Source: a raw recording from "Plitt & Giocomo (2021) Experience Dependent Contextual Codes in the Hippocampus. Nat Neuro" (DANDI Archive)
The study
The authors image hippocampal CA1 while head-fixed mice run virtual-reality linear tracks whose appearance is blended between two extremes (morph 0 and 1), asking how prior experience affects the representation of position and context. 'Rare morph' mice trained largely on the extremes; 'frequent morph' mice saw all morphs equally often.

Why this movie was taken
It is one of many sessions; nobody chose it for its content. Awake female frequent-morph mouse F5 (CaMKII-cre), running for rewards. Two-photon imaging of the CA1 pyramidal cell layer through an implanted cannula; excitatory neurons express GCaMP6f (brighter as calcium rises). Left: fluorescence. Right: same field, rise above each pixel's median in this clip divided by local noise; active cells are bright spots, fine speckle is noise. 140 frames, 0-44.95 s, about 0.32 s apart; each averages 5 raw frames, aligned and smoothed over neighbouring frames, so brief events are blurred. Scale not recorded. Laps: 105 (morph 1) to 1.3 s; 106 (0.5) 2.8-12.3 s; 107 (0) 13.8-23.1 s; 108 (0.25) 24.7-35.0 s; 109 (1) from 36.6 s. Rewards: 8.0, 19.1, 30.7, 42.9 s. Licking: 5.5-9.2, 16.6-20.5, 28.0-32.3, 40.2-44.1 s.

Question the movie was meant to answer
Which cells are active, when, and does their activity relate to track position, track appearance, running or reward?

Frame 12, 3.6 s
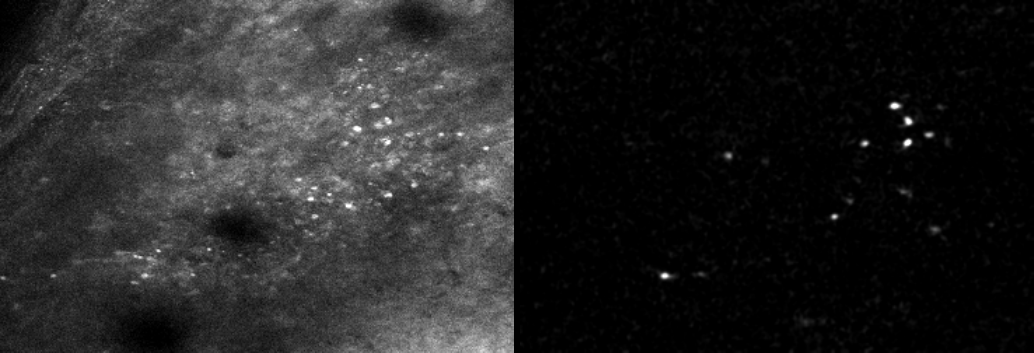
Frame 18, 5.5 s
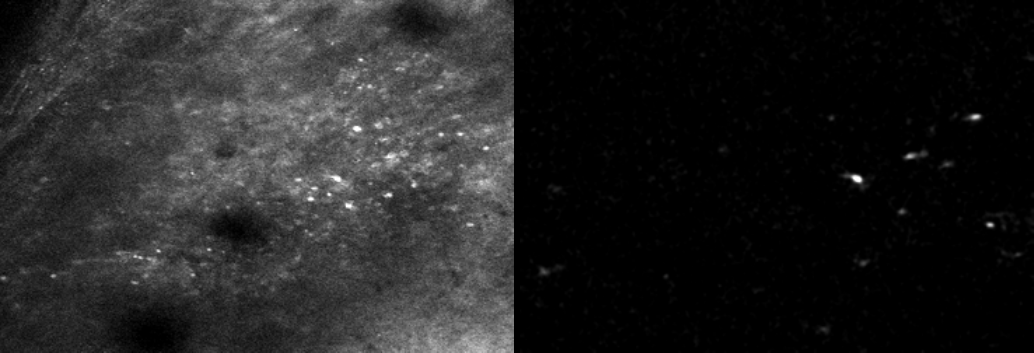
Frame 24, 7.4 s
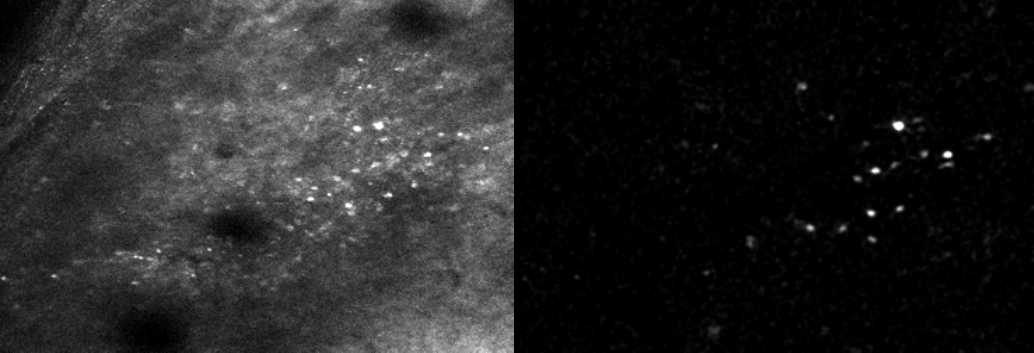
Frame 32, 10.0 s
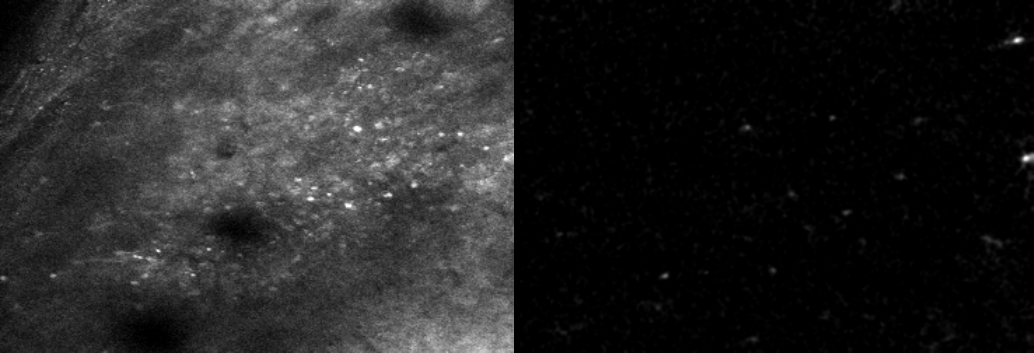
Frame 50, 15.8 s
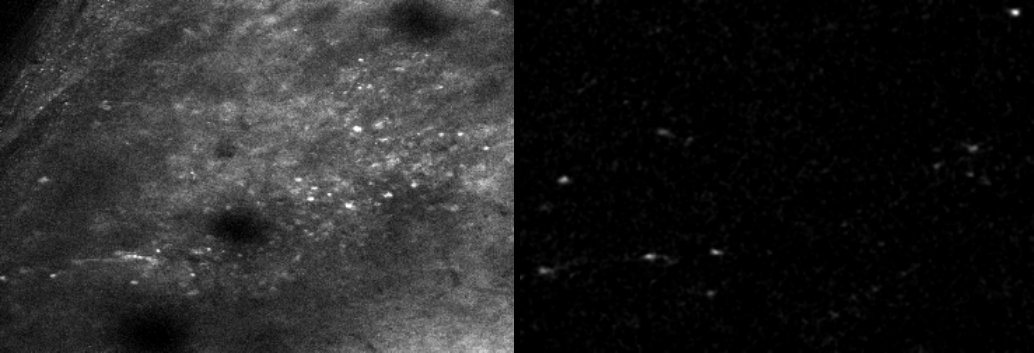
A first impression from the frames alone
Alternate-lap ensembles: some cells join laps 106 and 108, another joins 107 and 109. Seen: two strong pre-reward neurons (6-8 and 28.5-31 s) fire on laps 106 and 108. On 107 both are silent; on 109 one is silent and the other weak. A third does the reverse, firing near 265 cm on 107 and 109 (about 18.4 and 41.1 s). Dense-patch groups open 106 and 108, while 107 and 109 open with scattered cells. A smooth code for appearance would not readily make morphs 0 and 1 share a cell that 0.25 and 0.5 lack. Inference: cells may separate blended from extreme tracks, or alternate by lap, as in lap- or event-specific rate coding known from other CA1 work. Lap parity and blended/extreme status are fully confounded here. A few cells on four laps could also do this by chance.

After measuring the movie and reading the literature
No proof of alternating cell groups across laps
Three brain cells out of 161 spots did seem to fire on every other lap of a virtual track, but outside those three the pattern is weak, one of them was probably also active on an earlier lap that breaks the rule, and four laps cannot tell a rule from chance.

First, what is missing. Separating lap parity, blended-versus-extreme coding and chance needs many laps. This excerpt has four comparable ones, so the decisive test cannot be run and the cause is untested.

The cells are real. All 3 of 3 named neurons behave much as described: A and B give full-scale events at 259-281 cm on laps 106 and 108, with A silent on 107 and 109, B silent on 107 and weak on 109; C fires at 264-270 cm on 107 and 109 only. Positions and baselines are stable. Averaging and smoothing span about a second, so they could not make an alternate-lap pattern; excerpting four laps could make chance look like one (inference).

Two ensembles are not established. Of 161 merged spots, 107 are active, 86 on one lap only. Of 18 two-lap cells, 12 alternate where 6 are expected (p 0.004). That count favours the reader, and 9 of 15 remain without the named cells (p 0.031). But 9 of the 12 are the pair 106+108 and only 3 are 107+109. In the same place, 6 of 10 alternate (p 0.077), and 3 of 7 without the named cells (p 0.43). A within-cell lap shuffle gives corrected p of 0.018 in the activity panel and 0.065 or 0.21 in plain fluorescence. All these treat cells as independent; by lap, only three pairings exist. Start-of-lap groups in the patch are 9, 7, 7 and 4 cells; laps 106 and 108 share four and other pairs at most one.

Lap 105, odd and morph 1, gives evidence against both rules. A spot within 1-2 pixels of cell A is decaying there as the clip opens, and at 380-445 cm lap 105 resembles 108 (0.14), not 107 (-0.03). The two facts share cell A, so are not independent.

The measurement can see a returning ensemble: in mouse R2 two morph-0 laps around a morph-1 lap correlate 0.63, with 23 cells in the same place. In this mouse two laps of the same nominal morph reach 0.10, with running different. Speed differences do not follow the alternate pairing.

My reading (inference, about 65%) is unreliable firing, some similarity between laps 106 and 108, and selection of striking cells. Independent dropout alone is not enough, and smooth morph tuning leaves cell C and the weak 107-108 overlap unexplained. The nearest paper opened, PMC9065029, already shows CA1 cells tied to part of a morph series; PMC8137926 shows CA1 lap-to-lap unreliability. Only cell C, one cell on two laps, is left over. The source paper could not be read.

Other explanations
1. Blended versus extreme tracks coded separately (about 8%). For: A, B, C; the 12 of 18. Against: 107+109 only 3 of 18, correlation -0.005 to 0.11 by scaling; A probably active on morph-1 lap 105; 105 tail unlike 107, both extremes (-0.03).
2. Lap parity or event-specific rate coding (about 4%). Same evidence for. Against: as above, lap 105 being odd; of nine 106+108 cells only 4 keep their place, so most are not rate changes at a fixed field.
3. Speed or reward-position differences (about 15%). Matched-position speed differs least between 108 and 109 (2.9 cm/s) and by 9.7 for 106-108, 9.5 for 107-109, so speed does not produce the alternate pairing. Rewards: 298, 287, 310, 316 cm; 106 and 108 are not closest. Licking and exact jitter of morph untested.
4. Imaging or display artefact (about 3%). A-C have stable positions and flat baselines; under 0.02% of pixels saturate and no ROI is active over 30% of frames, so the clip median is not hiding these cells' activity. Activity-panel scaling does affect the significance.
5. Chance alone, without any shared 106-108 similarity, is included in the best explanation; about 5% is left for causes not considered.

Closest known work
- PMC9065029 (opened at passages): the nearest. CA1 over a geometric morph series; heterogeneous single-cell responses, some cells with a field in only a contiguous part of the series. Same: cells respond to part of a morph axis. Differs: freely moving mice, one environment per day, no lap alternation. Left as new: only cell C's joining of both extremes, one cell on two laps.
- PMC8137926 (opened at passages): trial-to-trial CA1 and CA3 fields in VR; CA1 less reliable than CA3. Same: lap-to-lap unreliability. Differs: no morphs, centred on novelty.
- PMC10706252 (opened at passages): VR fields stable, remapped or vanished between days or reward blocks. Same: turnover. Differs: not single laps, no morphs.
- PMC9489210 (opened at passages): contextual rate modulation between two tracks and in replay. Differs: not lap-specific.
- Event-specific lap coding (Sun et al. 2020): seen only as a citation, not opened; a lead.

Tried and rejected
- Whole-session regression: the decisive test; cannot be run, only 45 s (700 of 26,013 raw frames) is available.
- Tracking A-E and G across sessions: fields overlap (0.30, 0.40), local matches 0.27-0.61; no secure identity. One strong event at A's mapped place at the end of lap 27 (match 0.27) not counted.
- Within-cell lap shuffle as proof: positive in the activity panel, unstable in plain fluorescence.
- Independent dropout as the whole explanation: my first-draft wording; withdrawn after a check (12 of 18, and 9 of 15 without the named cells).
- Observed overlaps were compared in a check with a rough 'expected' count (11 against 8.0 for 106-108; 2-4 against 8.5-12.1 for the others); its denominator includes only active cells, so it overstates chance overlap, and I do not rely on it. Taken at face value it favours the reader's pairing for 106-108 and not for 107-109 (4 against 12.1).
- Processing: each frame averages 5 raw frames with 1-2-1 smoothing, roughly 1 s, much shorter than a lap, so it cannot carry an event to the next-but-one lap. Excerpting matters most: four laps confound parity with blended/extreme.
- Limits: position interpolated from a 2-s table; lap 109 compared only to 317 cm. A check was an empty script.

